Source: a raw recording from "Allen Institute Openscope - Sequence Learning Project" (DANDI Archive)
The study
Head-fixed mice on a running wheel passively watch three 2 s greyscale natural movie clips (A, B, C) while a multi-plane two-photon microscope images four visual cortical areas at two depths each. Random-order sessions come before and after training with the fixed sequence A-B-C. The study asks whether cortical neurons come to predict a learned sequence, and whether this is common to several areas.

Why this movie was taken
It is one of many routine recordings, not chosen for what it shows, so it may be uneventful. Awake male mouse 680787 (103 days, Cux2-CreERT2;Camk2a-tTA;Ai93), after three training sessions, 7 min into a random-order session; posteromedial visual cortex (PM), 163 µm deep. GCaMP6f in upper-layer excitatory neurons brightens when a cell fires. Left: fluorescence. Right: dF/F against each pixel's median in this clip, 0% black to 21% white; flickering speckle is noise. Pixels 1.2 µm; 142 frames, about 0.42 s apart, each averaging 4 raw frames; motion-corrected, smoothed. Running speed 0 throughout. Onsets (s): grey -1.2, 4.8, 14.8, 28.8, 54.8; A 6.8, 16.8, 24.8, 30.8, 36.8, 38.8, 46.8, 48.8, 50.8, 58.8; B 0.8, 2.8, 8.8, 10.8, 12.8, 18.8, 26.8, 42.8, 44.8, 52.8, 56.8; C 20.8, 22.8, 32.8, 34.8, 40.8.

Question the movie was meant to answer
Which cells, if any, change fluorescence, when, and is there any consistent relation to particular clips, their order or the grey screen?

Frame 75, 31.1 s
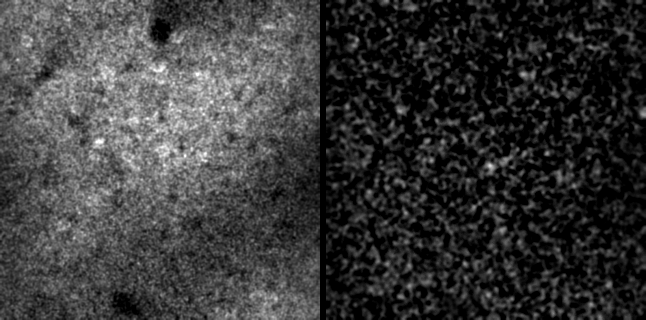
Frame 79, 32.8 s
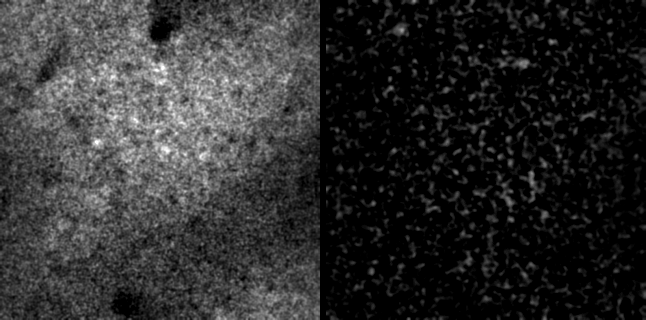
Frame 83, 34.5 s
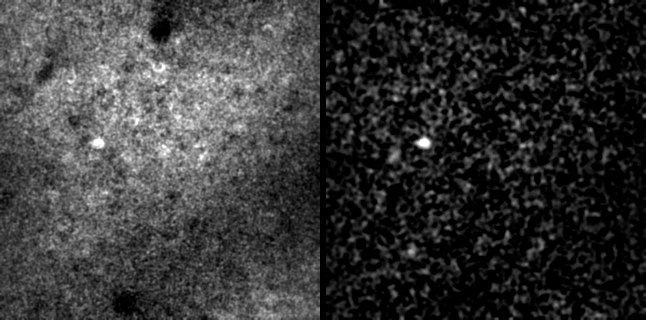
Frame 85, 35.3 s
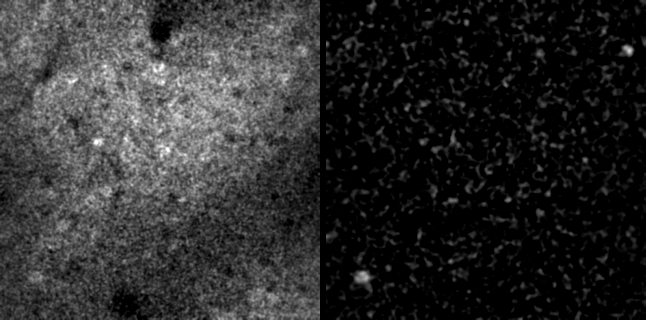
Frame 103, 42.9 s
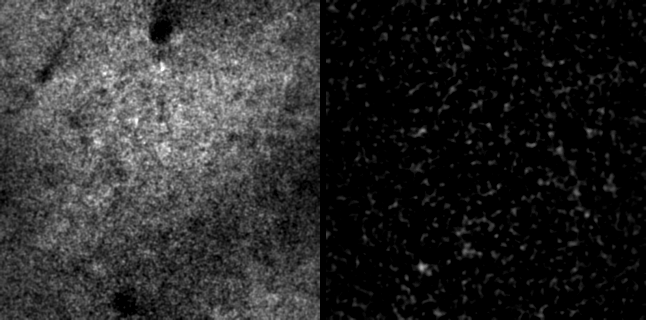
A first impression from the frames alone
For one stretch of the clip a different set of neurons answers the same movies. In the As starting at 36.8 and 38.8 s the brightly resting neuron is silent and the 0.8 s A group is weak or absent. A soma that was not active in earlier As fires strongly 1.0-1.4 s into the first and again 1.1 s into the second. The C neuron also misses its only C (onset 34.8 s) just before this, then returns at 42.0 s. The late-A neuron keeps responding (38.7, 40.8 s), so this is not a general loss of visual drive. Substitution of cells, rather than uniform weakening, suggests a changed input. My guess is a gaze shift that puts other image parts in the receptive fields, or a switch of cortical state. A small focus shift is the main rival.

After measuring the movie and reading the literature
Usual responders weak together in two showings
In 2 of 9 showings of one film clip, back to back, four brain cells that often answer it early were weak or silent while one other cell fired; this may be a shared dip in responsiveness or just unreliable cells missing together, and one extra cell does not show that another group took over.

The deciding test, eye position and pupil at every A of the session, cannot be run on these files, and several tests that could be run weaken the claim.

What is seen: 4 of 4 named neurons that often fire 0.4-1 s into clip A are weak or silent in 2 of 2 consecutive As, at 36.8 and 38.8 s. Taken together these are the two lowest of nine showings. The side cell is weak rather than absent. One upper-margin soma fires in both (26 and 11%), with only a marginal response at A16.8 (7%), and the late A neuron responds normally (15% each).

The imaging plane did not measurably move: structural correlation, position and resting brightness are unchanged, and a 20% mixture of another session's plane would have lowered the correlation. Averaging four raw frames could hide weak responses, but equally in every showing.

Is the joint failure more than coincidence? For the named cells, yes (p=0.0009), but they were chosen with hindsight. For automatically chosen cells it depends on the threshold: p about 0.05-0.09 at 4 to 5 sd, and nothing at 3 or 3.5 sd. When cells are chosen without the tested pair, this pair has the fewest hits (2 of 14), but that is only rank 1 of 8, and a stricter choice ties it with its neighbour. Two of the four cells also miss A50.8, and the main B neuron misses all five Bs from 26.8 s, so long silences are ordinary here.

Is there a second set? Not shown. It is one clear soma, and shuffles give as many pair-only cells 19.5% of the time. Without that soma and the late cell the two As are no more alike than other As. The soma answers none of 16 As in two other sessions of this mouse.

In 1 of 5 other movies, the same mouse and field a week later, four A cells miss three As and then answer three, alongside slight wheel movement (six showings). But only 1 of the 6 named cells takes part, and activity also rises in the late grey screen and Cs, so this is partly a general increase. Running does not correlate significantly in the lateromedial movie.

The C neuron's miss may be separate: both immediate repeats of C are weaker than the first showing.

I favour a shared dip in responsiveness (45%) only slightly over independent misses (38%); a gaze shift remains possible (13%). Cause is untested. The nearest opened paper, PMC9481246, already links repeat-to-repeat similarity of movie responses to pupil and running; PMC8397750 and PMC7018721 describe variable responding cells. What is left is one short instance in PM of a known kind of variability.

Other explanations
1. Independent, unreliable cells missing together, noticed afterwards (about 38%). For: single-cell reliability 33-78%; two of the four early cells also miss A50.8; the main B cell misses all 5 Bs from 26.8 s; threshold dependence in a check. Against: p=0.00085 for the named cells, though chosen with hindsight.

2. Gaze shift (about 13%). For: early cells lost, late cell kept, one soma gained. Against: only one clear gained cell, and such pair cells arise by chance in 19.5% of shuffles. Untestable here without eye position.

3. Focus or motion (about 2%). Against: checks. The control is a blend of planes, not a z-stack, so a micron or two is not strictly excluded.

4. Adaptation or context. It may explain the C cell (29 then 10%; 29 then 3%; n=2 repeats). It fits A poorly: A36.8 follows C as does the strong A24.8, and A48.8 is a strong repeat.

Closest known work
Nearest opened: PMC9481246 (passages). Same: passive mice, repeated natural movie, similarity of population responses across repeats depends on pupil and running; eye position examined in supplements. Differs: Neuropixels, 30 s movie, mainly V1, blocks more than an hour apart as well as repeats. Left as new: only that a joint dropout over two showings, 4 s, is seen in PM cells of a mouse with a still wheel, one instance.

PMC8397750 (passages). Same: two-photon L2/3, sparse episodes with fixed timing and variable gain, high trial-to-trial variability. Differs: V1, week scale, GCaMP6s.

PMC7018721 (passages). Same: active neurons change across trials of one natural image. Differs: V1, static images.

PMC13738441 (opened, abstract only): fixational eye movements account for nearly all shared variability beyond the trial average in marmoset V1, the gaze rival.

Not opened, search abstracts only: PMC8397766, PMC4534383.

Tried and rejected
- Missing and not possible here: aligning eye position and pupil to each A, full-session traces, and correlation with a z-stack.
- Came out against or weak: threshold sensitivity, leave-pair-out selection, named cells in other6, stimulus specificity of the other6 rise; substitution shuffle; running in other3.
- Focus or motion: negative. Saturation 0.03%; image mean 85.0 in window against 85.8 outside.
- Frame phase: frames at +0.6 to +1.1 s cover the early peak in both As.
- Whole-field drop: +0.15% and -0.34%, inside the range of other As.
- Processing: averaging 4 raw frames blurs timing and lowers small peaks, so weak responses may be scored as missing. It applies equally to every showing and cannot select these two. The per-pixel median baseline is constant over the clip. The 60 s excerpt can make a chance gap look special.
- Coarse similarity matrix (0.13) replaced by a latency-tolerant one (0.51). Checks failed in part and were rerun as 13 and 20.
- My first submission gave shared gain 65% and called the observation confirmed; a check lowered both.

